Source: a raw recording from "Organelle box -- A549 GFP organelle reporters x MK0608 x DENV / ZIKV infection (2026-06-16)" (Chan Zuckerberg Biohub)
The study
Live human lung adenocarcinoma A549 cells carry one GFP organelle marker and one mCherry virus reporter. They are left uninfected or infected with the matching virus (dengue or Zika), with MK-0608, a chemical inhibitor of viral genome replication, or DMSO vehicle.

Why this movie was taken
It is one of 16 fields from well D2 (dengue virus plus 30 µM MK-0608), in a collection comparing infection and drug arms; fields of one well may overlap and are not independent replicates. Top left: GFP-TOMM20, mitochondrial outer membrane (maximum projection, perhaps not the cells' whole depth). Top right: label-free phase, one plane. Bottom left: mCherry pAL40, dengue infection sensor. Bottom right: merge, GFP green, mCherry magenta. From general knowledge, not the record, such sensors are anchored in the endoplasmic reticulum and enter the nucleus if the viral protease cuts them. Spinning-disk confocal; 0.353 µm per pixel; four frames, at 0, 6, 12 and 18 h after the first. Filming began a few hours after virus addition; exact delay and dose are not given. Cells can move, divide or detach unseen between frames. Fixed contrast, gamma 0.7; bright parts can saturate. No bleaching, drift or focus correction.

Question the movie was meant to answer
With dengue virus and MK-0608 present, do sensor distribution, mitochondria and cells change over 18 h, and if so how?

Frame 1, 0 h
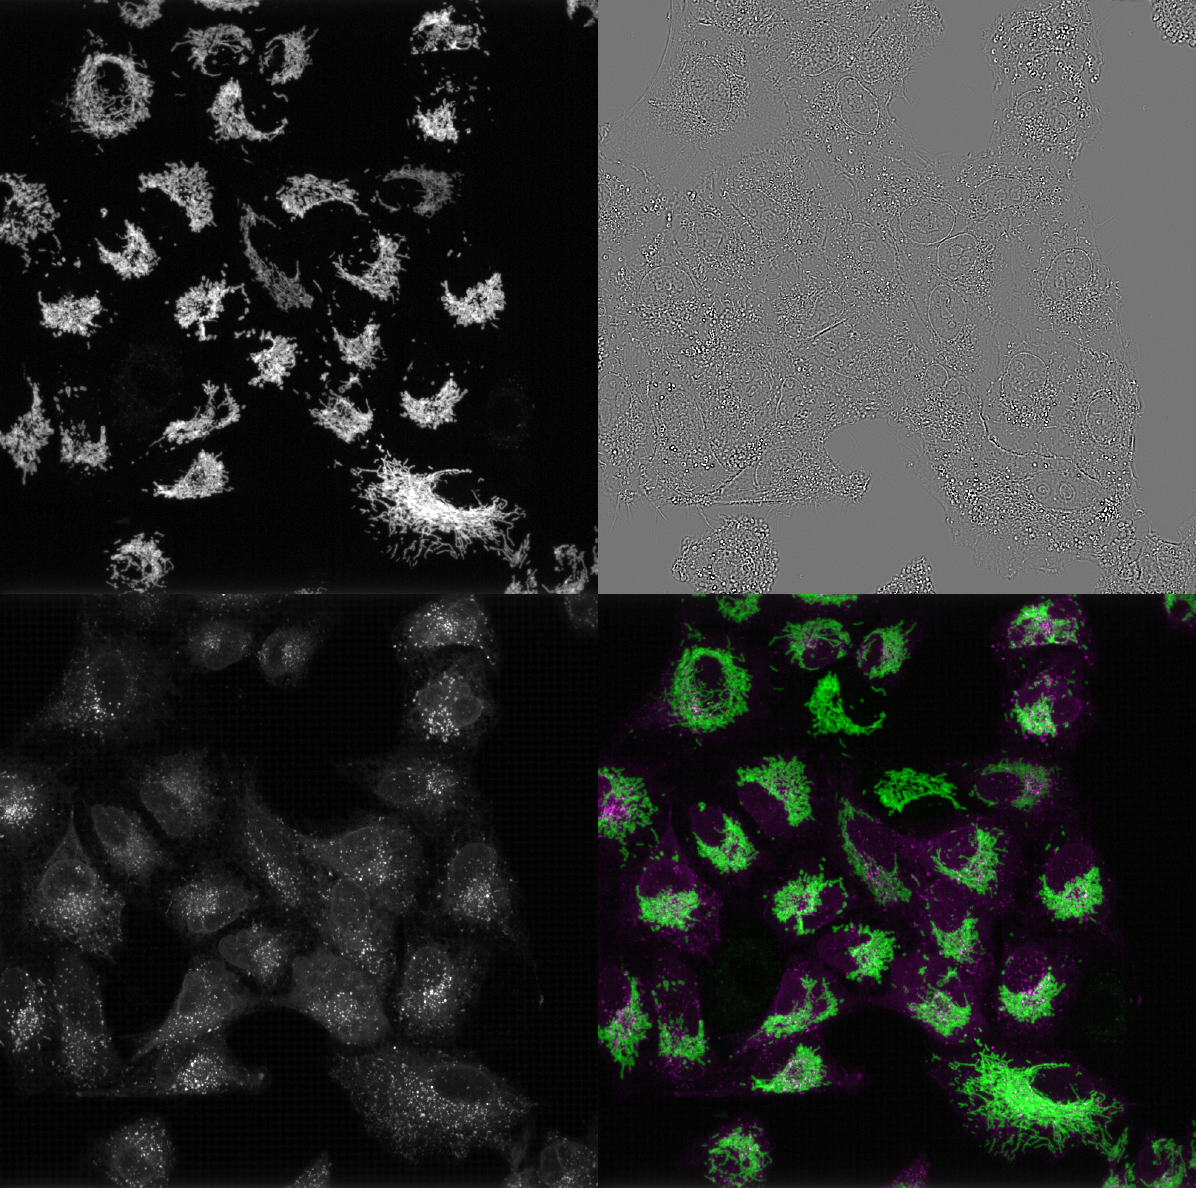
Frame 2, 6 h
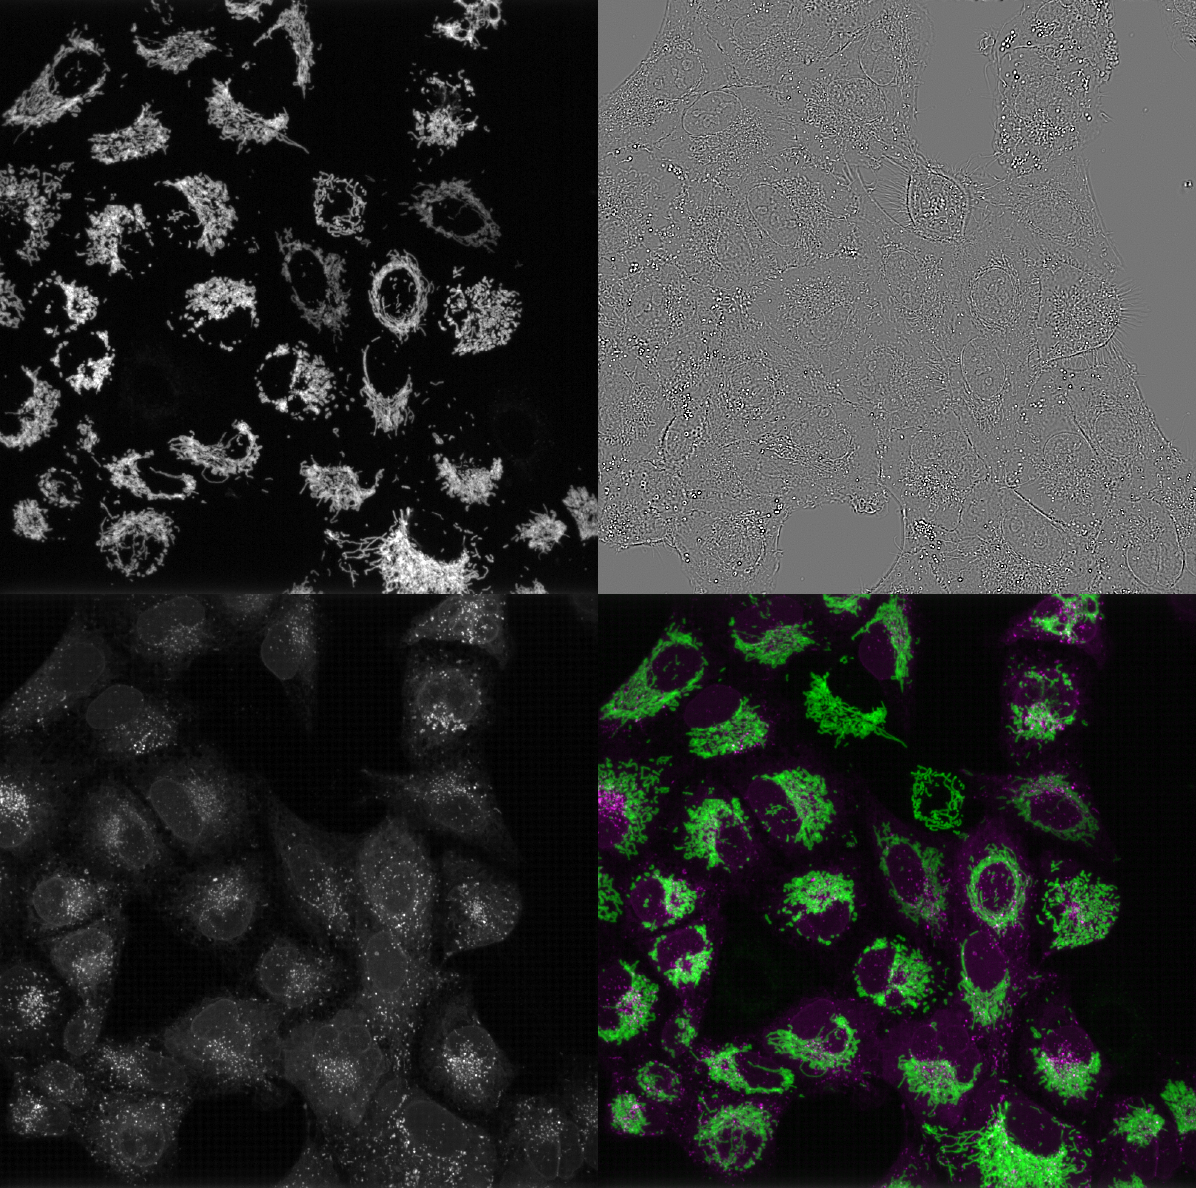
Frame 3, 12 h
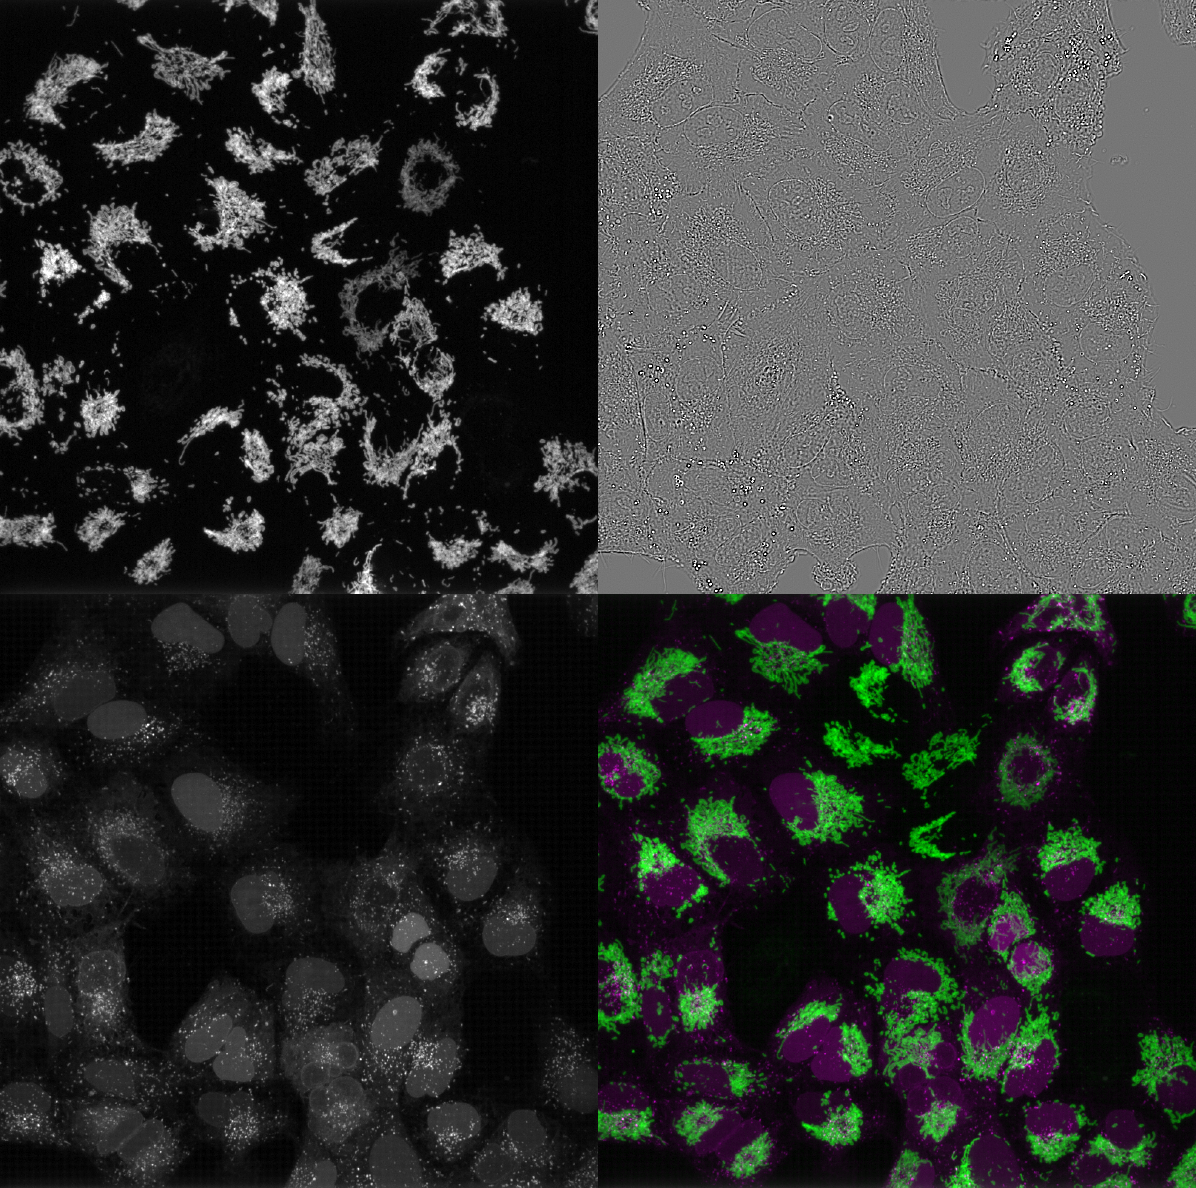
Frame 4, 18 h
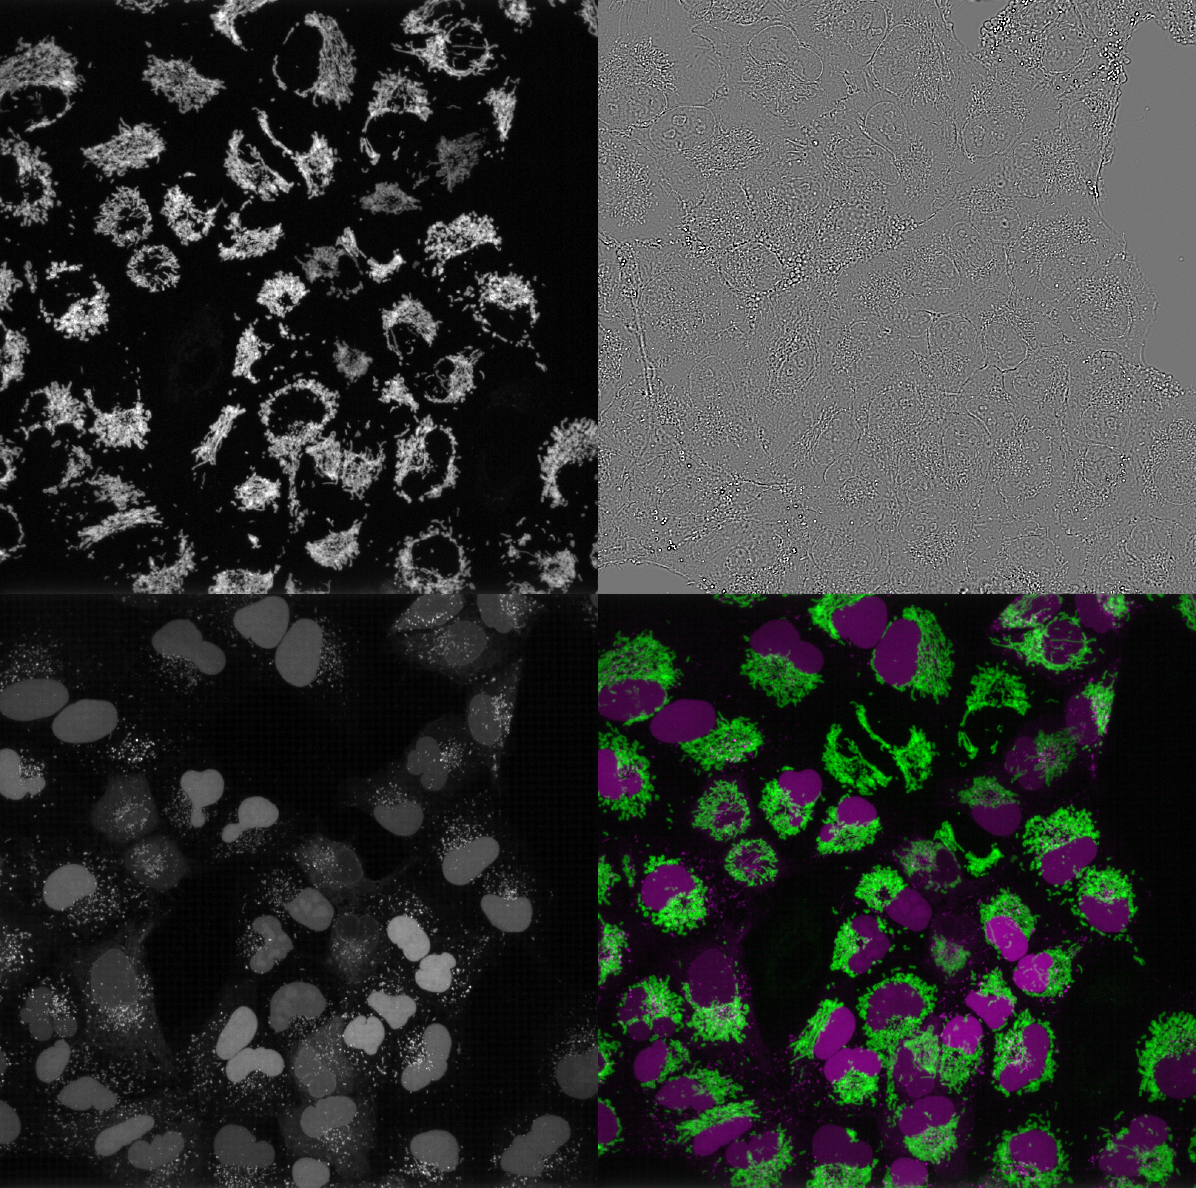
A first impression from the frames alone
Notched, bilobed and narrow-necked nuclei become common as the sensor fills them, often with organelles in the notch. Seen: most filled nuclei at 12 h are oval, whereas several at 18 h are kidney-shaped or bilobed, including two odd-shaped neighbours; mitochondria and sensor puncta often lie beside the indentation. Inference: a one-sided perinuclear mass of viral membranes, with its cytoskeletal cage, may press on the nucleus. Faulty division, binucleation or crowding could give the same outlines. Filling also makes outlines easier to see, so part of the increase may be detection. The vehicle-treated infected field reportedly has such nuclei earlier, which would tie shape to infection stage rather than to the drug.

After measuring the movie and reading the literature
Dented nuclei in dengue-infected cells, cause untested
In one dengue-infected, drug-treated field, 6 of 29 sensor-filled nuclei were strongly dented, lobed or dumbbell-shaped at 18 h, but a sharp rise over time was not shown, similar shapes occur in uninfected cells, and pressure from viral membranes could not be tested.

What could not be tested comes first: there is no DNA, lamin, viral-membrane, centrosome or cytoskeleton marker and no frame through mitosis, so the cause of the nuclear notches is unknown.

The shapes are seen. At 18 h, 6 of 29 usable filled nuclei in this dengue plus MK-0608 field are strongly concave, including a C shape and two dumbbells. The claimed increase is not shown: 3 of 19 at 12 h against 6 of 29 at 18 h, with unchanged medians. Deep notches did go from 5/19 to 11/30, and 12 h outlines are poor, so a rise is not excluded.

At least three unfilled nuclei already look lobed at 0 h, and D2_12 has lobed rims at 0-6 h. In tracks, two mildly dented nuclei were dented before 18 h; three of the six strongly concave ones are inferred daughters, including dumbbells lying where one oval nucleus stood at 12 h. None of the six was shown to have had its strong shape at 6 h, which weakens the simple pre-existing account.

Mitochondria are richer on the notch side in 11 of 15 main-field notches, which is suggestive but not significant, and in 23 of 28 in vehicle-treated C2_11. A discarded earlier measurement gave no clear puncta preference in the main field. Uninfected cells also carry one-sided puncta beside kidney-shaped nuclei, so the puncta are not evidence for viral membranes. Most filled nuclei in D2_0 are not strongly concave (8 of 9).

The main field cannot be separated from uninfected cells (6/29 against about 6/61, P=0.19), but C2_11 has 20/47 (nominal P=0.0001 against uninfected). This difference speaks for infection, yet it compares automated outlines of filled nuclei with unblinded hand assessment of partly hidden rims, in one infected field, with nuclei treated as independent.

Could the image processing produce it? GFP is a maximum projection, so mitochondria above or below can appear beside or over the nucleus and inflate notch association. How the sensor channel was projected is not stated; a projection can fuse overlapping nuclei into lobed outlines, and a single plane could cut a smooth nucleus. Fixed contrast and gamma shift edges slightly. These do not readily make isolated dumbbells, but can affect touching pairs and counts.

Nearest opened paper: PMC13288479 reports one-sided West Nile and Zika replication vesicles with a vimentin cage in A549, without nuclear-shape measurement in the passages read. PMC5303270 shows dengue disturbing spindles in HeLa. What remains new is only a preliminary concavity count. The record has no paper.

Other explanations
1) A viral replication mass or its cage presses on the nucleus (first reader). For: notch-side GFP in C2_11, 23/28; West Nile and Zika gather vesicles on one side of A549 nuclei in a vimentin cage (PMC13288479); excess in vehicle-treated infected cells. Against: puncta and one-sided organelles also occur in uninfected cells, so they do not mark viral membranes; notch-side enrichment in the main field is 11/15, not significant. Untested mechanism; about 25% as a main cause.
2) Infection disturbs mitosis or nuclear reassembly. For: near mirror-image dumbbells, 3 of 6 strong shapes inferred daughters; DENV-2 spindle and centriolar defects in HeLa (PMC5303270). Against: no mitosis seen; daughters in uninfected cells were not measured, so ordinary division may do the same. About 25% as a contributor.
3) Crowding. For: C2_11 and D2_12 are crowded and D2_0 sparse. Against: dumbbells in the main field lie in fairly open space. Density was not measured; open.
4) Detection by filling: certainly contributes; could by itself account for part of the vehicle-uninfected difference because puncta hide concave sides of unfilled nuclei.
5) Infection stage or drug: vehicle 20/47 v drug 6/29, P=0.08, one well each; open.
6) Overlap, projection or segmentation error: likely for a few touching nuclei; does not explain the isolated dumbbells and C shapes.

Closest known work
Nearest opened: PMC13288479 (passages): West Nile and Zika in A549, replication vesicles cluster on one side of the nucleus at the microtubule-organising centre, with aggresome and vimentin cage. Same: cell line, one-sided perinuclear mass. Differs: not dengue, no drug, and no nuclear-shape measurement in the passages read. Left as new: only a preliminary count of nuclear concavity in live dengue-infected A549 cells.
PMC5303270 (passages): DENV-2 and Zika cause supernumerary centriolar foci and spindle mispositioning in HeLa; not interphase outline.
PMC11578589 (passages): Zika replication organelles in a perinuclear cage-like compartment; no nuclear-deformation passage found.
PMC13517270 (opened): Zika NS3 compartment beside the nucleus; no match for shape terms.
PMC9640912 (passages): dengue cleavage reporter moving into the nucleus; not shape.
PMC7381349 (passages): Zika organelle changes; no nuclear outline.
PMC4350100 (not opened, abstract only): nuclear lobulation from faulty reassembly after YB-1 loss, uninfected cells.
PMC7354628 (not opened, abstract only): dengue/Zika protease acts on nucleoporins.

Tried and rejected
Automatic thresholds merged neighbours. A first seeded segmentation took in puncta; its notch angles (main field median 68 degrees, 10/21 within 60; C2_11 median 35, 20/32) are reported but not relied on. Some C2_11 outlines of touching nuclei may still be wrong in a check. Polar tracing of unfilled rims jumped onto puncta and missed obvious lobes; discarded. Hand polygons were made for 17 non-oval uninfected nuclei only: 3 in A2_8 (0.80, 0.88, 0.89) and 3 in B2_8 (0.71, 0.84, 0.87) below 0.90; the other roughly 44 were judged oval by eye. Hidden concave sides make an undercount likely. D2_12 was judged by eye only. A check failed on an import.

